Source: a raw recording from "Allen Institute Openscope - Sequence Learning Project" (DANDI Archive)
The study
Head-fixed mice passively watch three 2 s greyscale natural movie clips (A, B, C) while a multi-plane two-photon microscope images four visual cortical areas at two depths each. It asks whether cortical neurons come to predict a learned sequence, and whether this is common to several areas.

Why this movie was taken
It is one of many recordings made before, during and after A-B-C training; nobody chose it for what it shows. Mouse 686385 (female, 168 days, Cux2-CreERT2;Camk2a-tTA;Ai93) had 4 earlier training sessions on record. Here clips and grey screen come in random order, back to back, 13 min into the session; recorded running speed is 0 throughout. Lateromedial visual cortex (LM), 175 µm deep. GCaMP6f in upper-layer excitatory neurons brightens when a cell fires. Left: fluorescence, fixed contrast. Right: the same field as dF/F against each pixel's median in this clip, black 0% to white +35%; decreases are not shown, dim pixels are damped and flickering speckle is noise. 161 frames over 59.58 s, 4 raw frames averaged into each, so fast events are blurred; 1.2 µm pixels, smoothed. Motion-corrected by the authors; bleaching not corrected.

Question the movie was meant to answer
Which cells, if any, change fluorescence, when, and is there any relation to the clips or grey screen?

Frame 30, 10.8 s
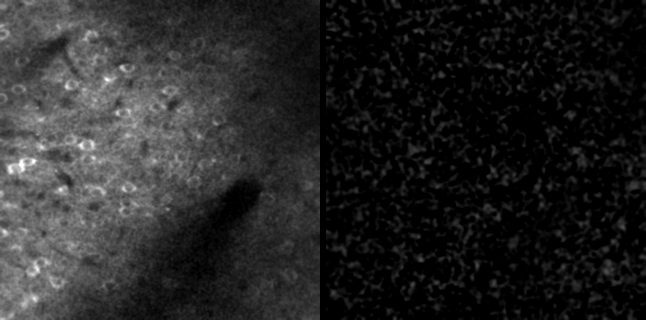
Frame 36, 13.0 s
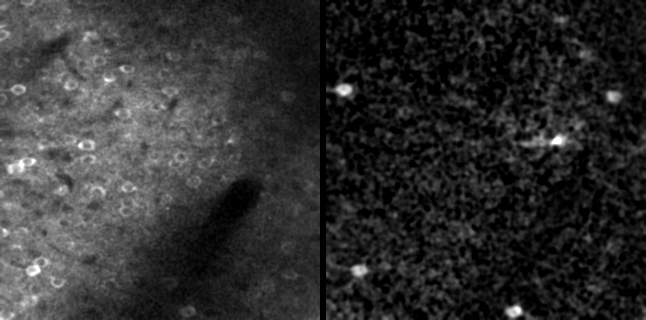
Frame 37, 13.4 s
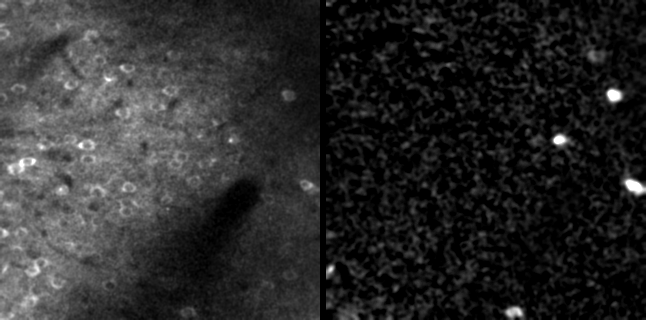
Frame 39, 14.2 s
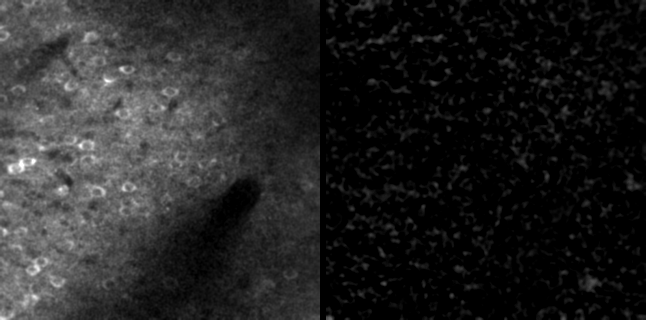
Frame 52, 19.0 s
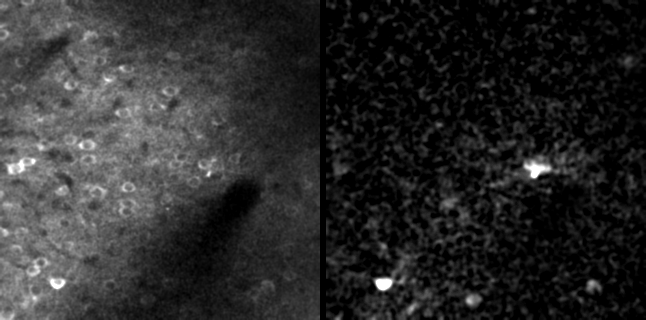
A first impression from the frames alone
Two C-selective LM neurons fire at every clip C onset while almost everything else is silent. Seen: both somata rise within about 0.5 s of all nine C onsets (e.g. 13.0, 15.3, 25.3, 39.1, 57.3 s), after A, B, C or grey. Outside C, one never rises and the other does so once. They survive three C clips in a row. Both are hard to see when silent. Known: natural-image responses in mouse visual cortex are sparse and usually variable, so 9/9 is unusually reliable. Inference: a few dependable cells carry clip identity at its opening images. My summary suggests a possible match to two less reliable C cells a week earlier. A gain in reliability with experience would be new, but this movie cannot show it.

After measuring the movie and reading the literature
Same brain cells pick one clip, week apart
In a resting mouse, two visual-cortex cells fired near the start of all nine showings of clip C in one minute of film, and what appear to be the same two cells also preferred clip C a week earlier, when they responded clearly to only six of ten.

First, what could not be tested: reliability over whole sessions, the same field before training, and eye or pupil state. All claims rest on one-minute excerpts.

Two somata in the dim part of this LM field fired near the onset of clip C in nine of nine presentations. Cell P rose 24-58% and cell Q 28-54%, peaking within about 0.6 s. Neither answered A (0/9) or B (0/5); Q never answered grey and P did so once clearly. Each kind of preceding stimulus worked, though B came before C once only. The events are local, in the fluorescence panel as well as dF/F, and not explained by shifts of at most 0.2 pixel. The observation is confirmed.

The field is sparse but not silent. A third, less selective cell answered all nine C clips at a 10% threshold, and two cells answered A on seven of nine trials. P's two grey rises fall at the only two C-to-grey switches, a possible offset response.

Such reliability is not unusual here. Every-trial cells for one clip appear in three of five other movies, all other mice, including one with no earlier training on record. Training is therefore not needed.

A week earlier, during fixed-order training, two C-selective cells sit at the registered positions. Whole-field registration was moderate, but local patches match clearly, and the coincidence has a chance of about 0.002. I take them to be P and Q. They answered six of ten C clips and 0/19 others. This supports the first reader's possible match, not a gain with experience: 6/10 versus 9/9 is not significant, and P answers 9/10 at a lower threshold.

One lead remains. In training, P and Q amplitudes rose and fell together (r = 0.92, ten trials); in random order they did not (r = 0.00, nine trials), and a bootstrap of the difference excludes zero. Against a population effect, the other five C-cell pairs in the training minute reach at most 0.49, and some pairs in random-order movies correlate strongly. Arousal, gaze, adaptation, expectation or ordinary drift could all cause it; the mechanism is untested.

The nearest paper I opened, PMC8397750, reports V1 movie responses that keep their timing and change gain across weeks. PMC8397766 notes that higher areas remained to be tested. Two LM cells in one mouse are a small new case of this known kind. I found no source paper.

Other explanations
1. Motion, bleed-through or neuropil artefact: under 2% (shift at most 0.2 px, local, background-subtracted).
2. Chance in a sparse population: excluded for P and Q (1e-7 per cell, 68 ROIs). The loose count of six selective cells only equals the shuffle maximum (mean 1.37), so no claim is made about how many cells are selective.
3. Gain in reliability with training (6/10 to 9/9): about 15%. Against: per-cell Fisher p = 0.09; at a 15% threshold P already answers 9/10 a week earlier; the two minutes also differ in order (fixed versus random), time in session (38 versus 13 min) and noise (P 4.9% versus 2.6%). Needed and not possible here: full sessions and the pre-training random session.
4. Shared gain change between the blocks (arousal, gaze, adaptation, expectation): about 45%. For: P-Q trial correlation 0.92 (peak) or 0.94 (area) in the training minute versus 0.00 or -0.08 in the random minute; bootstrap difference excludes zero (0.25-1.48; 0.42-1.73). The two A cells, locally matched (r = 0.67, 0.52), are weak a week earlier (1/9 A versus 7/9 and 5/9). Against: of six pairs of C-preferring ROIs in the training minute only P-Q is strongly coupled (others -0.16 to 0.49), and pairs in random-order movies reach 0.75-0.95 with 5-8 trials. So it is a pair effect, not shown for the population. Ordinary week-to-week gain drift is an equal alternative. No eye data.
5. Onset contrast rather than content: about 5%. Grey-to-A drives neither cell. P's C-to-grey rise (2/2 versus 0/4 other-to-grey, 0/5 C-to-A/B) was found post hoc.

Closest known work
Nearest, opened at passages: PMC8397750, mouse V1, repeated movie; sparse episodes stable in time, unstable in gain across weeks. Same: same moment of the movie, different strength a week apart. Differs: V1 not LM; one repeated movie, not several clips in random and fixed order. What is left as new: two LM cells from one mouse keeping a clip preference for a week, and one pair's change in coupling.
PMC8397766 (opened): V1 movie responses drift; the authors say higher visual areas remain to be tested.
PMC7018721 (opened): in V1, patterns of responsive neurons vary between trials although 'a few cells were reliably active'; flashed still images.
PMC10619982 (opened): most visual thalamo-cortical units have movie-fields, also in immobile mice; electrophysiology, V1 and AM-PM.
PMC9981605 (opened): V1 gratings, higher gain for unexpected than random; different stimulus and area.
PMC4534383 (abstract only): shared multiplicative gain in visual cortex.
PMC10849505 (abstract only): multi-day sequence learning in V1 layer 2/3.

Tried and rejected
Motion, saturation, spliced frames, drift. Preceding stimulus: no visible effect. Reliability as special to trained mice: rejected. Cell R a week earlier: peaks at most 5% on C at the mapped place and no local image match (r = 0.08), so not evidence of recruitment. Population-wide gating in training: not supported; a hand-placed cell S did correlate with P at 0.75, kept as weak. Global brightness as the cause of weak C trials: no clean relation. At a 10% threshold P answers B 4/10 in the training movie, but noise there is 4.9%, so this is about two noise units. Within the five strongest training trials P-Q r is 0.63 (peak) or 0.80 (area), so much of 0.92 is a strong-versus-weak split.

